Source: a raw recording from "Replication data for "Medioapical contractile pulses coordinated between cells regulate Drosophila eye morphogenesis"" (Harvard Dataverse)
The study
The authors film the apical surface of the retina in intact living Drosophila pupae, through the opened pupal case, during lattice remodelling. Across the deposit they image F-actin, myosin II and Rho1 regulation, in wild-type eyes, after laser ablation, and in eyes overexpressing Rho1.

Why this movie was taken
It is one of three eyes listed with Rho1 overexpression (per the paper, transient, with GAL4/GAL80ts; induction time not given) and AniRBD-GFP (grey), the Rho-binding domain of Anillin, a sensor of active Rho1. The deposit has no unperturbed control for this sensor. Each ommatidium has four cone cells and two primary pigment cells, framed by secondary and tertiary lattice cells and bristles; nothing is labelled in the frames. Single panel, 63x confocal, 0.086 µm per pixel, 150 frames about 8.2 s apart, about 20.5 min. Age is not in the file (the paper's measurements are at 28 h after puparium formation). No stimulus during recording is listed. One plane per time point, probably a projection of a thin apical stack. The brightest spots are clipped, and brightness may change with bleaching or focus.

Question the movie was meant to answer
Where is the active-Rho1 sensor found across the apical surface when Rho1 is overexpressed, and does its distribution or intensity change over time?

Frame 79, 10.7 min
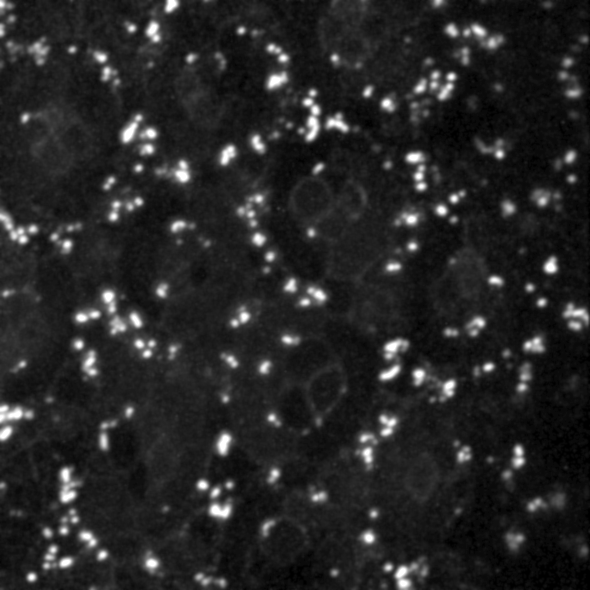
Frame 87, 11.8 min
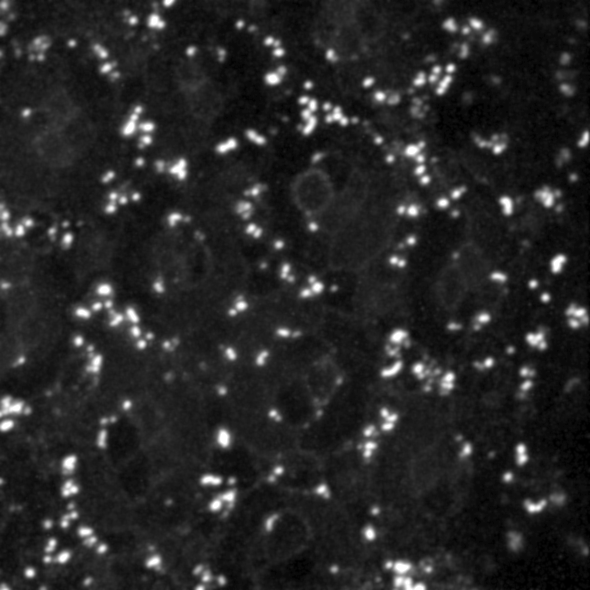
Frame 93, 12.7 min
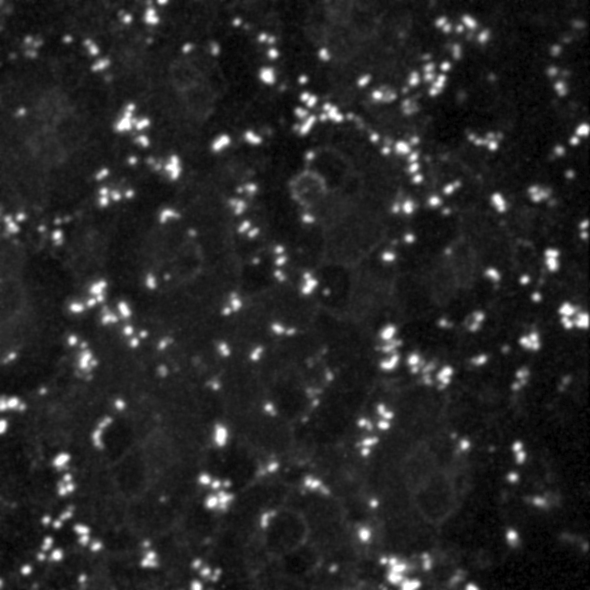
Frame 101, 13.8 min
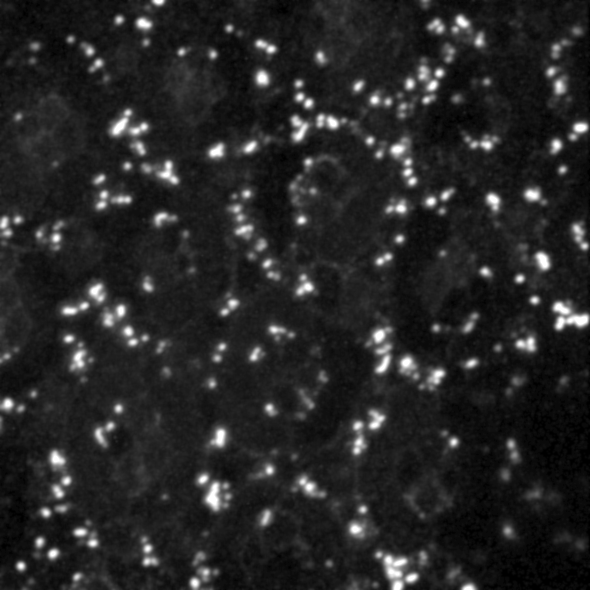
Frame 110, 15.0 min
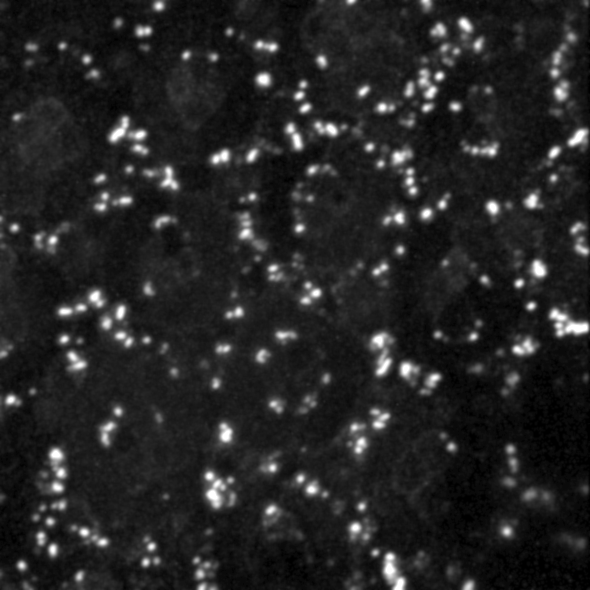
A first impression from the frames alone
Touching cone cells change oppositely, then the second cell closes about a minute after the first. Seen: the left cone cell's rim brightens at 3.2-3.4 µm (to 11.8 min), then shrinks to about 1.9 µm by 13.4 min and breaks into puncta. The touching upper cell opens from about 1.3 to 2.0 µm meanwhile, then its own arc brightens and condenses by 14.3-14.6 min. The surrounding arc keeps its diameter. Inference: contraction of one cone cell may stretch its neighbour and trigger or permit the neighbour's Rho1 activation, so the quartet exchanges area at nearly constant total. A simple focus shift would not readily move neighbours oppositely.

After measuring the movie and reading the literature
Cone cells swell, then pinch shut in turn
In fly eyes with extra Rho1, ten traced lens-forming cone cells all widened and then shrank, eight of them with a brighter rim of an active-Rho1 sensor; in one group neighbours did this in turn, but only three of six touching pairs showed one cell widening while the other shrank, so no trigger between neighbours is shown.

What needed testing was whether one cone cell's closing opens and then activates its neighbour. Causation cannot be tested in these movies, and the counts speak against a rule: a follower widened while its touching neighbour shrank in 3 of 6 traced pairs, and the full sequence of opening, then closing about 2 min later, appeared in 1 of 6.

What is seen is an individual cycle. The apex widens and looks dark, sensor gathers at the rim, and the apex shrinks, often leaving bright puncta. Area rose and fell in 10 of 10 traced cells, which I picked because they pulsed. Rim signal rose at least 1.3-fold in 8 of 10; in those 8 the summed rim signal also rose, so the rise is not just crowding along a shorter edge. In 2 of 10 it barely rose, 1.06 and 1.08-fold.

In the central ommatidium the left cell fell from 8.2 to 2.5 µm² (frames 83-100) as its rim nearly doubled. The upper cell opened from frame 78 and closed by about 110; a tracing-free dark-area count confirms this. The reader missed a third, right cell that shrank first. Left and upper were truly opposite only for about frames 84-92, and total area was not constant. The upper cell opened before the left area fell, but the left interior was already filling with sensor, so order alone does not settle cause.

Pair correlations do not decide either way: most change sign or vanish with a flatter tracing prior, and shifted traces gave similar negative values in about 30% of cases. Lags in touching pairs range from 0 to about 4 min.

The best-supported account is slow, Rho1-sensor-associated cycles in individual cells with variable phase, perhaps with passive area exchange. That Rho1 causes the shrinkage, and that overexpression is needed, is untested; there is no unperturbed control. Frame averaging did not create the areas or rims, since single frames agree, and there is no focus jump in the window. The thin projection, without a membrane marker, could still turn doming into apparent area.

The nearest paper opened, PMC3174941, shows Rho1-probe pulses matching apical area, in asynchronous cells, after DRhoGEF2 overexpression. PMC8180261 reports pulsatile apical myosin in cone cells. What remains is the cone-cell Rho1 rim and its variable timing in the traced cells. The source paper could not be opened; its title concerns pulses coordinated between cells.

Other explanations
1) Contraction of one cone cell stretches its neighbour and triggers its Rho1 (the reader's reading). For: 3 of 6 touching pairs include a follower widening while the leader shrank; the left interior was filling as the upper opened. Against: 3 of 6 did not; T_Q was already widening before T_R shrank; X_low did not enlarge as X_R closed (7.4->6.0); total area is not conserved; only 1 of 6 shows the full sequence. Ablation or optogenetic contraction would be needed and cannot be run here. About 8%.
2) Passive, partial area exchange without triggering, on top of variable phases: compatible with the best explanation, about 35%, not exclusive.
3) Focus, tilt or domed apices crossing a thin projected stack. For: interiors switch between dark and diffusely bright; no membrane marker or z-stack, so apparent area may include doming. Against: no jump in the window, smooth sharpness, the rim rises in one cell beside an unlit neighbour. Sole cause about 10%; some contribution likely.
4) Sensor condensation into aggregates: explains the end puncta (the record notes aggregates), not the area cycle. About 10%.
5) Chance: about one pulse per cell per window; time-shifted copies gave r at or below -0.56 in about 30% (rough, its range printed nan).

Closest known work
PMC3174941 (opened passages), the nearest: in amnioserosa overexpressing DRhoGEF2, a GFP Rho1 probe pulses with a 4-min period matching apical pulsation; cells contract and expand asynchronously. Same: Rho hyperactivation, Rho1-sensor pulses tied to apical area, neighbours not synchronous. Differs: embryo tissue, another sensor, no cone quartet or order.
PMC8180261 (opened passages): pulsatile apical-medial myosin II seen live in cone cells of the pupal retina. Same cells; no Rho1 sensor or paired area phase in the passages read.
PMC4445457 (opened passages): ventral furrow; neighbouring pulses compete by force balance unless ratcheted. Same question; different tissue.
PMC4656187 (abstract only): amnioserosa area fluctuations of 1.5-6 min. PMC9000090 (abstract only): excitable RhoA model of pulsatile contractions.
Left as new: active-Rho1 sensor rims during cone-cell shrinkage in 8 of 10 traced cells, and variable timing within a quartet.

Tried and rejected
Constant quartet area: rejected (1.5-fold change). Left shrinkage as the cause of upper opening: not supported by area order, though early left sensor rise cannot be excluded. Pair correlations as evidence either way: rejected as prior-dependent; with a flat prior upper-right goes from -0.76 to +0.07, T_P-T_Q from +0.65 to -0.16, C_L-C_B from +0.31 to -0.16, T_Q-T_R from -0.33 to +0.01; only T_P-T_R stays strongly negative (-0.94, -0.74) and those cells are not a clear touching pair. The flat-prior traces were not checked on overlays. Fixed lag: rejected (0 to about 4 min). Frame averaging as the source: rejected for the traced areas and rims (single-frame tracing agrees). Focus jump or duplicates: none in the window; the first sharpness proxy was rounded too coarsely, redone in a check. Not run: tracing in Eye 2, unbiased cell sampling, arc diameter, Utr-GFP movies.

